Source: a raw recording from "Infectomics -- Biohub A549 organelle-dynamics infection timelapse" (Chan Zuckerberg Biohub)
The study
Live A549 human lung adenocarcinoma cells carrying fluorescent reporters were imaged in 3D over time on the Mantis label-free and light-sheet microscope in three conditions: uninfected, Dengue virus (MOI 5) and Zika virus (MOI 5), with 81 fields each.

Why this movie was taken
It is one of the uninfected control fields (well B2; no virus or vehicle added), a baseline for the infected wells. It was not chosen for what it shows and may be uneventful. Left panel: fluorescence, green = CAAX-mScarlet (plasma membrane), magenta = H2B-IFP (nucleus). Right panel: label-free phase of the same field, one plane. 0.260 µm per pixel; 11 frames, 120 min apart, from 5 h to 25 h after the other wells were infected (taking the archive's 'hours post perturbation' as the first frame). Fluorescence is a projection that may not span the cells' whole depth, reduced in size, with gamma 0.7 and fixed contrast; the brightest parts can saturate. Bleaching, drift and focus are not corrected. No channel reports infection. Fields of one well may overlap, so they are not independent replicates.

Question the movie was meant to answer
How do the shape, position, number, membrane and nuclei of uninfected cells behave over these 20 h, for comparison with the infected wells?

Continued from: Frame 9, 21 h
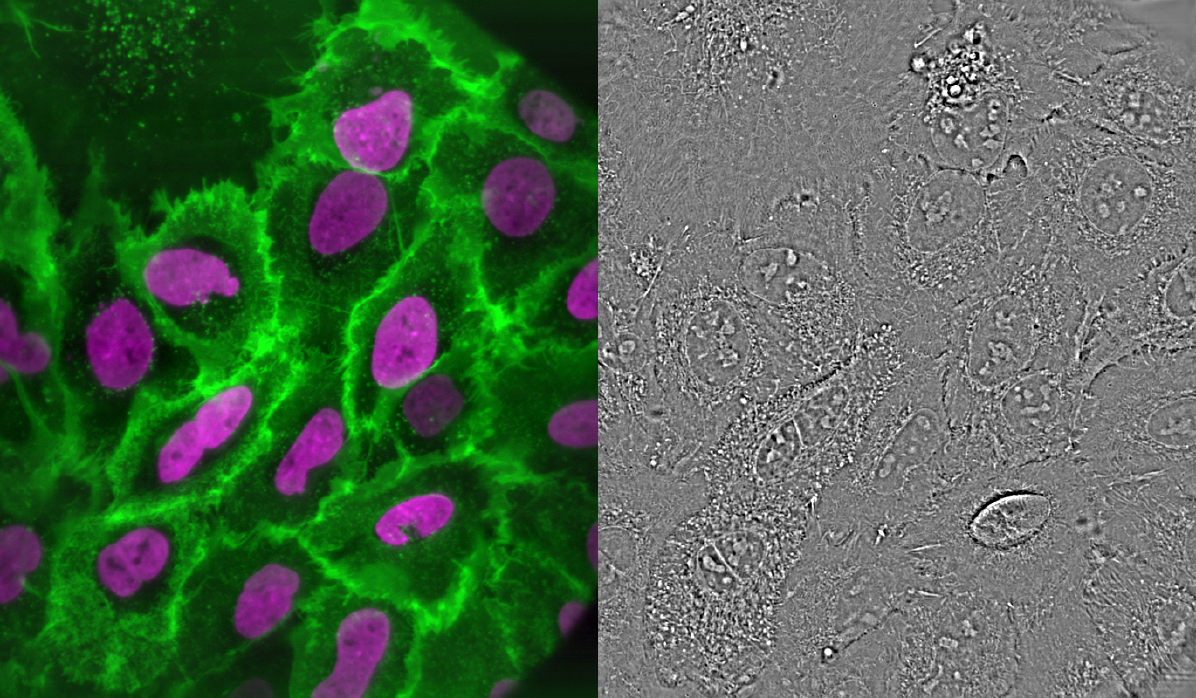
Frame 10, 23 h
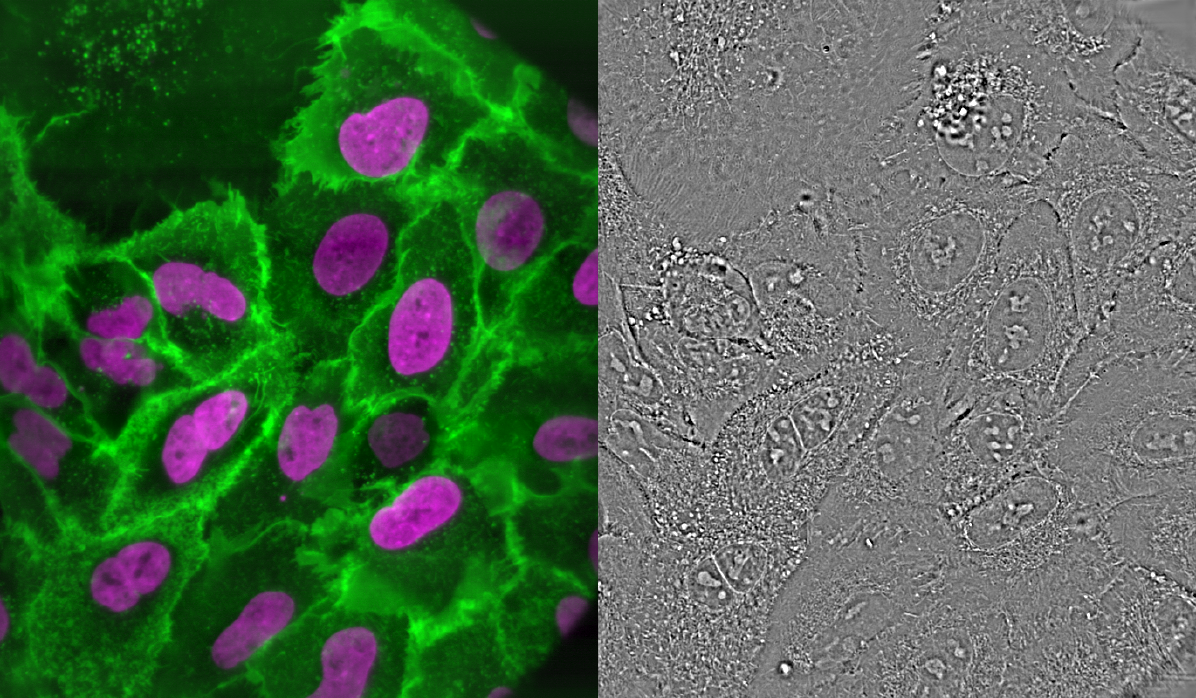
Another cell, beside the margin cell with the terminal knob, has probably divided. Its single smooth nucleus has given way to two smaller, creased nuclei lying face to face, and phase shows a contracted body with sharp borders and dense granules. The two hold roughly equal H2B, together matching the nucleus they replaced, and a thin CAAX line runs between them. Daughters in telophase or early G1 fit best.

The 19 h division's daughters are maturing as their nuclei round out and spread. The originally brightest cell beside them has recovered: its nuclear profile has re-expanded from about 195 to 300 µm², its notch has filled and its steep phase rim has faded. That compaction was therefore reversible and was neither division nor death. The granular pair of nuclei still abuts inside one outline, supporting binucleation.

The terminal knob has become a full second lobe, so large-scale nuclear deformation now fits better than my suggested bleb. In the vacuolated cell, the droplets again press a notch into the nucleus while a spiky lamella spreads past the margin, supporting reversible indentation in a living, motile cell. The central bright-H2B cell has moved only about 6 µm, continuing the same way, with a tapered end between its upper neighbours.

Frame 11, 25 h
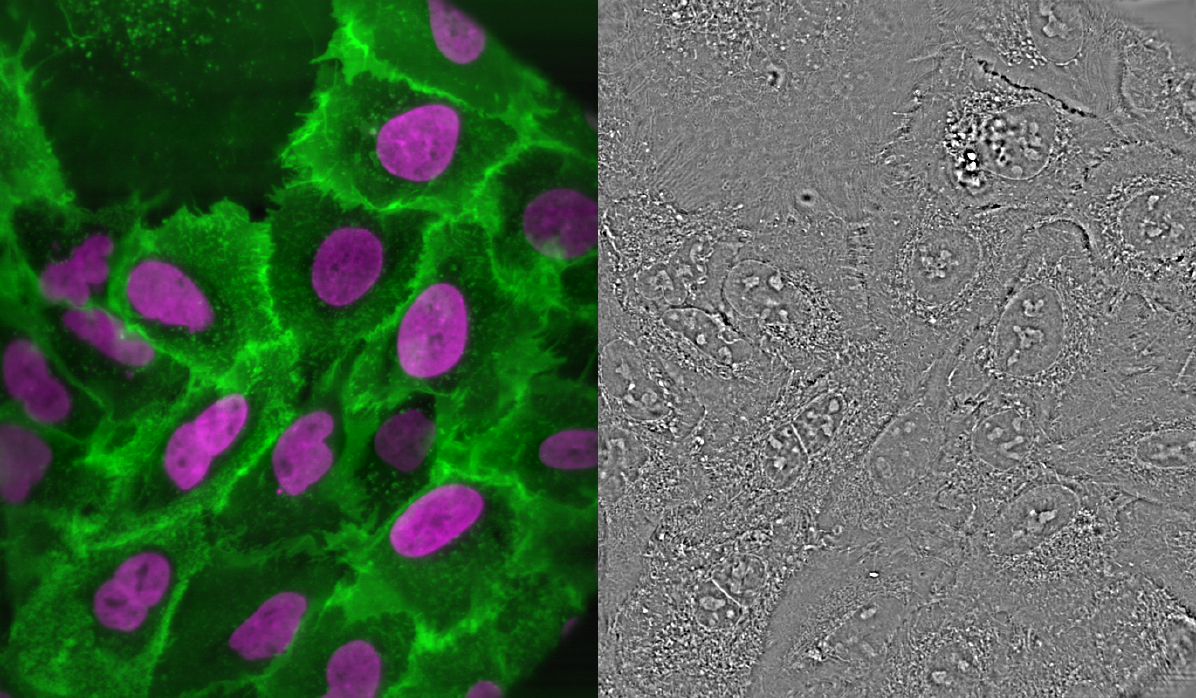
The division first seen at 23 h now looks convincing. The two creased nuclei have moved apart, a CAAX border runs between them, and the contracted body has flattened in phase, as expected of daughters respreading in early G1. Each still holds about half the H2B of the nucleus they replaced, which makes deformation of two older neighbours unlikely. The lower nucleus has smoothed into an elongated oval, but the upper one, now nearer the free margin, is more deeply lobed, perhaps from crowding or uneven envelope reassembly.

Beside them, the two-lobed nucleus has become a broad oval, supporting reversible deformation. The granular pair still abuts inside one outline, crossed by its phase line, which favours lasting binucleation. The 19 h division's upper daughter has a deeper side notch, and the tiny H2B spot that lay just beyond that nucleus at 23 h now touches it, possibly a micronucleus.

The vacuolated cell's nucleus has rounded again beside its persistent droplets. By 25 h, uninfected cells have shown probable divisions, chromatin bridges, binucleation, lobed nuclei, granules and vacuoles, so none of these alone marks infection. No cell was seen to die, although the droplets probably derive from an engulfed corpse.

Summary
Uninfected A549 cells form a sheet in which adhesion, actin-driven protrusion and contractility keep cells moving while most contacts are remade. CAAX borders and neighbours changed in nearly every interval from 5 to 25 h. Cells travelled up to about 25 µm between frames, and by 15 h the bright-H2B cell in the centre was a different one from that at 5–13 h.

Probable divisions appeared as new pairs of compact nuclei at 7, 13, 19 and 23 h, but mitosis was never caught. Both granular cells failed to separate: the 7 h pair shared one outline by 11 h, and the 13 h pair by 21 h after an H2B thread had joined its nuclei at 15–19 h. The 19 and 23 h pairs separated and respread.

Nuclei lobed, notched and rounded again, as expected if crowding and cell tension deform the envelope; one compacted at 19–21 h and recovered by 23 h. A dense body with H2B-positive spheres came to move with one cell from 11 h, then gave way to droplets by 17 h; that cell kept an intact nucleus and stayed motile. No cell was seen to die, though the body was probably a corpse and cells leaving view cannot be followed.

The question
This movie answers it partly. Shape and position changed continually without sheet breakdown (5, 11, 15 and 21 h). Visible nuclei stayed at roughly 20 to 24, so division did not visibly raise the number; cells crossing the field's edges make this a poor growth rate. CAAX stayed at borders and lamellae, with lasting puncta in granular cells. Nuclei were mostly smooth ovals, some lobed, paired or bridged by chromatin (15, 17, 25 h), without collapse. H2B dimmed mostly in the first hours, probably partly from bleaching. Two-hour gaps hide mitosis and make identities uncertain, and one field cannot give a baseline rate or show a viral effect. Binucleation and bridges occur without virus, so they cannot by themselves mark infection.

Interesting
1. Failed cytokinesis recurs here. Two neighbouring granular cells became binucleate (lower by 11 h, upper by 21 h), and the upper first carried a chromatin bridge. A second pair at the field's edge was bridged at 17 h, and in another control field of this well a bridge lasted from 9 to 21 h before the nuclei abutted. Unresolved bridges can lead to furrow regression in other human cells (PMC8699595). Confidence is high for binucleation and moderate for the bridge as its cause. Imaging every 5 min with confocal stacks, then lamin and DNA-content staining, would test it.

2. The dense body (5–15 h) and later droplets could be an engulfed corpse being digested. The body held H2B-positive spheres at 7 and 9 h, and H2B specks lay among the droplets from 17 h. Airway epithelial cells can ingest apoptotic cells (PMC7448217). Confidence is moderate: autofluorescence is not excluded, and engulfment itself was not seen. LysoTracker, a pH-sensitive corpse label and z-stacks would test this.

3. The area beyond the "free margin" probably holds a very thin cell. Even at 5 h its phase texture was about twice that of truly bare patches, and CAAX puncta and granules became dense there by 21–25 h. The margin would then be a contact with a flat, dim cell. Confidence is moderate; its nucleus is not visible. A wider field with phalloidin and DNA staining would settle it.

